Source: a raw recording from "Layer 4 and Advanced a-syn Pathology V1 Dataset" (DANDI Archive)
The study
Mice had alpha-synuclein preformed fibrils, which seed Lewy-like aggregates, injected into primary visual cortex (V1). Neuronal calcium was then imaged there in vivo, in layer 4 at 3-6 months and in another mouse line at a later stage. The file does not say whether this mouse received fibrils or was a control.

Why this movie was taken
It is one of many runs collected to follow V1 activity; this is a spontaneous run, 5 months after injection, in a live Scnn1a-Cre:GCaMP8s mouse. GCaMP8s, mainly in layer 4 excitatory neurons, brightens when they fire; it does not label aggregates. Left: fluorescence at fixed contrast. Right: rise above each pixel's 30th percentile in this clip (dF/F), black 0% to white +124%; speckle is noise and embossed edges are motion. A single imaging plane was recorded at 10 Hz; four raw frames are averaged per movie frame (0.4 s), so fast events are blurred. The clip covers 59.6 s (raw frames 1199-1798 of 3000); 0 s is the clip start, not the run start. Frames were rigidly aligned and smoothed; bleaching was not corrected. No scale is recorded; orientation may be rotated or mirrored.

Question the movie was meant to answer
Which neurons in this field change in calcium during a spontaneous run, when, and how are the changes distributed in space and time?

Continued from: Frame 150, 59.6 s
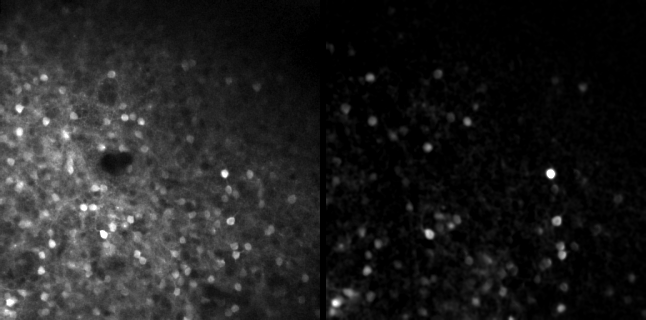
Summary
Layer 4 excitatory neurons combine thalamic and recurrent input. When they spike, calcium enters and GCaMP8s brightens, then dims as the calcium is cleared. Through this minute the population stayed sparsely active, with a few scattered neurons responding for about one to several seconds before others took over. Early responses rotated around the gap, probably a vessel, and across the field (0-16 s). From 16.8 s, three neurons rose nearly together, two neighbours above the gap and one of the steady pair below it, but decayed at different times by 23.6 s. Two adjacent neurons fired in turn from 30.8 s; the second stayed raised beyond 37.2 s. A neuron below the gap held the ceiling from 36.4 to 40.8 s, the gap-margin cell burst at 45.2 and 49.6 s and again toward 58.4 s, and the pair's responder fired again from about 55.6-56.0 s. At 56.4 s at least five neurons, mostly below the gap, rose in one step. A distant neuron was at the ceiling by 58.4 s. Many diffuse neuropil rises came with sideways smear or embossing, so tissue movement, with some slips in depth (7.6 s), probably shaped many of them; the 11.2 s rise came without smear and is unexplained.

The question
The movie answers partly. It clearly shows that a changing minority of the labelled neurons has strong calcium rises, intermixed with quiet cells and mostly staggered. Of about 130 responsive sites, between 1 and 14 were more than about 50% above baseline at any moment, typically five. The 0.0, 11.2, 23.6, 40.8 and 59.6 s frames show different mixtures, with some cells returning. The clearest partial synchrony is at 16.8-18.4 s and 56.4 s, and no population-wide burst is convincing. Weak events, exact order and shared neuropil input stay uncertain because of movement (7.6, 16.4, 29.2 s), field-wide brightness changes of about a tenth that reach the gap and dim corner (0, 35.2, 40.8 s), 0.4 s averaging, display saturation and the dim corner. One clip cannot give spike counts, firing rates or statistical synchrony, or attribute anything to alpha-synuclein.

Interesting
1. Adjacent neurons often differ in response timing and duration (30.8-37.2 s). They may receive different inputs or inhibition, or differ in excitability. I am confident of the mismatch, not its cause. Full-rate pairwise correlations, with paired recordings or single-cell optogenetics, would test it.

2. Some neurons return: the strongest early responder (2.8-4.4 s) is back at the ceiling at 56.4 s, the gap-margin cell bursts three times, and the cell below the gap is strong at 40.8 s and raised again at 59.6 s. They may form a preferred active subset, though brighter expression could favour their detection. Confident that they recur, unsure they are special. Compare event rates across the full run and sessions, against shuffled data.

3. One member of the steady pair is bright at rest yet shows only modest rises, the largest about 40% near 45 s during movement, while its partner fires strongly twice. High indicator level, raised resting calcium or cell damage could explain this; any link to synuclein is speculation. Z-stacks could check nuclear filling, lifetime calcium imaging could measure resting calcium, and matched phospho-synuclein staining could look for aggregates.

